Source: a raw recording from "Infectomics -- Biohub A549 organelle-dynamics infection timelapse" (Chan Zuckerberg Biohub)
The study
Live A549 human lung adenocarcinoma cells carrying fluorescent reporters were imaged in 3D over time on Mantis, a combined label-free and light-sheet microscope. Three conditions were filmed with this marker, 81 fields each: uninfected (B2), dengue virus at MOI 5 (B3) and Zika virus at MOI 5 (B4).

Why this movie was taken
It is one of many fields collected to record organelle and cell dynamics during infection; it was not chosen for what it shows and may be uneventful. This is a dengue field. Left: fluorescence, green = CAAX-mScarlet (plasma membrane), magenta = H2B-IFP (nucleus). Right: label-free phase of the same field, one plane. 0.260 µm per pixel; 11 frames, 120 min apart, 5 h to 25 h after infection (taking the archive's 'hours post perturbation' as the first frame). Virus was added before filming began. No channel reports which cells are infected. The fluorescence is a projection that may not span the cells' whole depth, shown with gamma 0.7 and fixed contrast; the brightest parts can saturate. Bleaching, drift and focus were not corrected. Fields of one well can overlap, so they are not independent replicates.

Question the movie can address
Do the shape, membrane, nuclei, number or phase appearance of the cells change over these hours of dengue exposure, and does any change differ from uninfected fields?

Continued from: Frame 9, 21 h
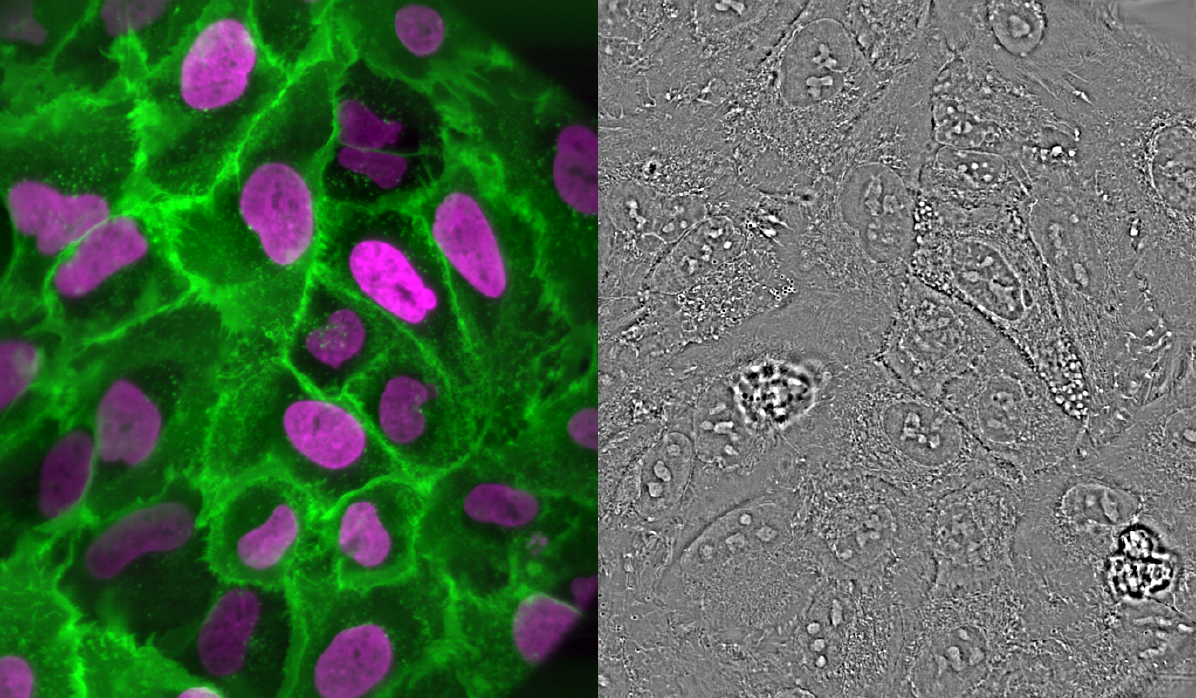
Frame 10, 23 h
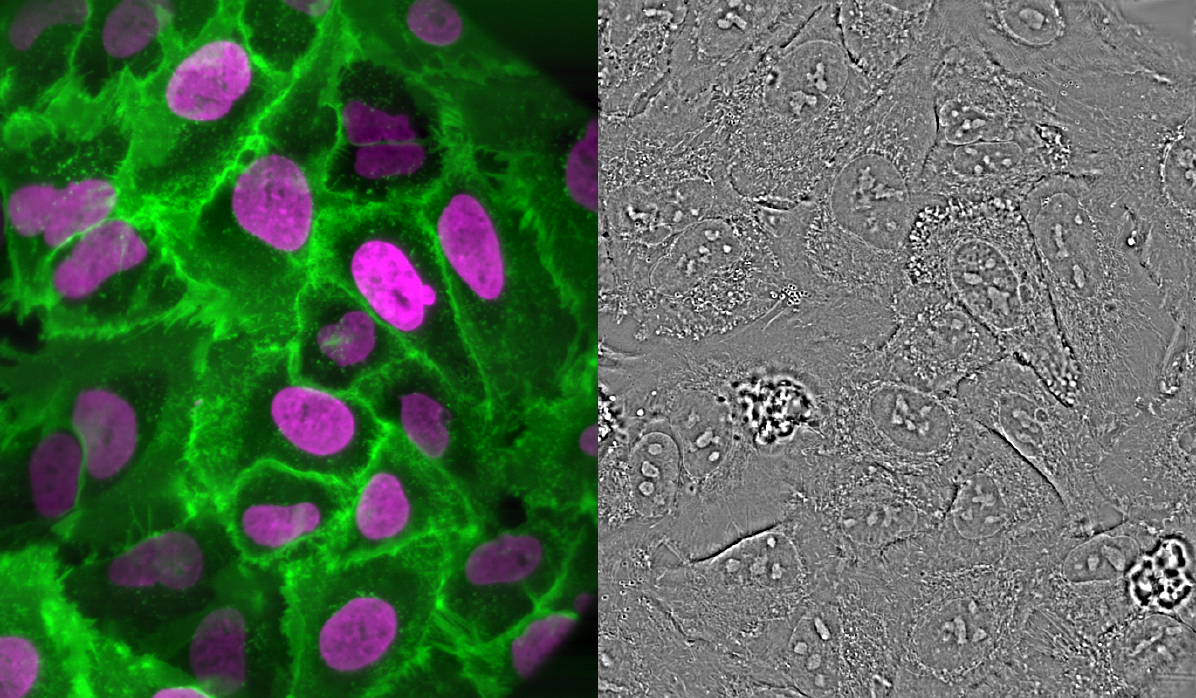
At the field's edge, a cell with an intact interphase nucleus at 21 h has probably died. In its place phase shows part of a shrunken, beaded, phase-dense body with round blebs beside it, its nucleus is gone from view and a CAAX-free gap has opened nearby. This resembles the apoptotic cluster of 17 h, but most of the body lies outside the field and no H2B fragment is projected, so rounding for mitosis or departure is not excluded.

The most recent daughters are settling into G1 and starting to compete for space. The one nearer the earlier daughters has gone from a compact cell to a broad wedge, pushing a ruffled CAAX margin, with a sharp phase edge, toward the notched earlier daughter. Its nucleus has filled out to a smooth oval, while its sister's has lengthened and folded. The notched nucleus facing the advancing margin has narrowed to a point, probably squeezed, and keeps its dim, now ring-like bud; bleb or micronucleus remains unresolved. In that cell's sister, CAAX puncta have gathered into a streak over the nuclear cleft, perhaps clustered endosomes or membrane folded into the groove.

The formerly contracted cell has broadened at one end, and its granules are spread out and less prominent, again tracking retraction. CAAX leaves small round voids at its narrow end, consistent with droplets or vacuoles. Its nuclear bud persists.

The older apoptotic remains are little changed. One more probable death at the edge does not by itself separate dengue effects from sporadic loss.

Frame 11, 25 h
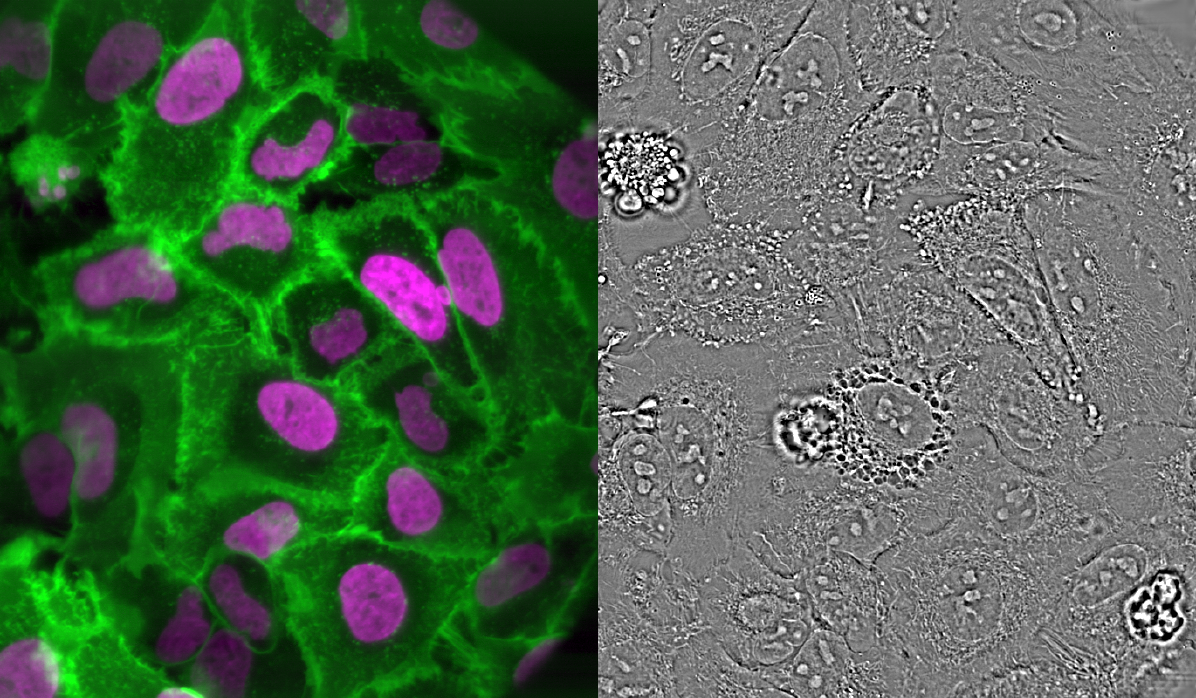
Division, death and a new cytoplasmic change all occur in this last interval. The cell above the budded, formerly contracted one has probably divided: its smooth interphase nucleus has given way to two crescent nuclei in separate CAAX borders, their hollows facing away from each other, as expected around the former spindle poles in early G1; together they hold about as much H2B signal as that nucleus did at 23 h. Near the lower margin, the long dim nucleus of 23 h has likewise been replaced by two smaller, similarly dim nuclei separated by membrane, a second probable division; the third dim nucleus beside them was already there.

Beside the first pair, one of two adjoining cells has apparently undergone apoptosis, leaving a rounded, blebbed body with separate H2B masses and a cell-free gap. This adds to the central cell's death and the probable one at the field's edge.

The cell touching the older apoptotic remains has developed, within two hours, a foam of phase-dark vacuoles around an intact interphase nucleus. CAAX does not outline them, so swollen ER or endolysosomes are possible. Zika virus makes cytoplasmic vacuoles in neural progenitors [PMC9555206], and dengue activates the unfolded protein response in A549 cells [PMC2045667]; uptake of debris could also explain it here, but a cell in another dengue field foams at the same hour without touching a dead cell.

Overall, proliferation persists. Three uninfected fields show neither foam nor comparable dying bodies at 25 h, so these late changes fit dengue, although no marker shows which cells are infected.

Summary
A549 cells hold a crowded sheet by pulling on substrate and neighbours, ruffling into free space, and rounding up to divide. CAAX-mScarlet reports their margins and H2B-IFP their chromatin. From 5 to 13 h the cells mainly crawled, overlapped and changed shape. A granule-rich cell contracted at 7 h, with a compact, bright nucleus, and had respread by 9 to 11 h. The budded cell withdrew at 13 h and became two rounded daughters by 15 h. A dim-nucleus cell was in apparent prometaphase at 17 h and had two daughters by 19 h, when another matched pair appeared below the earlier daughters. All three pairs returned to interphase. The broad central cell apparently died by apoptosis by 17 h, and neighbours spread over its place. A cell at the field's edge probably died by 23 h. At 25 h there were two more probable divisions, another probable apoptosis, and a cell with foamy cytoplasm. The other phase-dense clump was already present at 5 h, so it is not a death from this movie.

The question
The movie answers partly. Most changes in shape, nuclear form and phase texture reversed or fitted division and crowding. The sheet stayed spread, most nuclei stayed in interphase with nucleoli, and visible nuclear number ended roughly where it began or slightly higher, although cells crossed the field edges. Divisions at 15, 17 to 19 and probably 25 h show that exposure did not stop proliferation here.

Late death does differ from the uninfected fields examined. Phase-dense, blebbed material, a rough measure of dying cells and their remains, rose from about 140 to 1,050 µm² between 5 and 25 h here, and reached about 950 to 1,090 µm² in two other dengue fields. Three B2 fields had none at 25 h while their cells kept dividing. This fits dengue-induced death late in the first day. It is not proof: each condition is one well, fields may overlap, the dengue fields already held more debris at 5 h, old remains persist in the measure, and no marker shows infection.

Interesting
First, at 25 h one cell surrounds an intact nucleus with phase-dark vacuoles that were absent at 23 h. It touches older apoptotic remains, but a cell in a second dengue field foams at the same hour without touching a dead cell, and no such cell appears in three uninfected fields. That makes debris uptake a weaker explanation; swollen ER or endolysosomes remain possible. ER and LAMP1 markers, dengue NS3 or dsRNA staining, and faster imaging would separate these.

Second, the granule-rich cell's contraction was reversible, and its granules became prominent and faded more than once. I am confident of the recovery, less so that retraction drives the granules. Lipid-droplet dye and a myosin inhibitor would test this; frequent imaging would exclude an aborted mitosis.

Third, the budded cell divided, and one daughter later carried a notched nucleus with a small, dim bud. This could be missegregated chromatin, which can activate cGAS after rupture, or a simple bleb; confidence is low. Staining for lamin, centromeres and cGAS, plus high-resolution 3D imaging through mitosis, would decide.

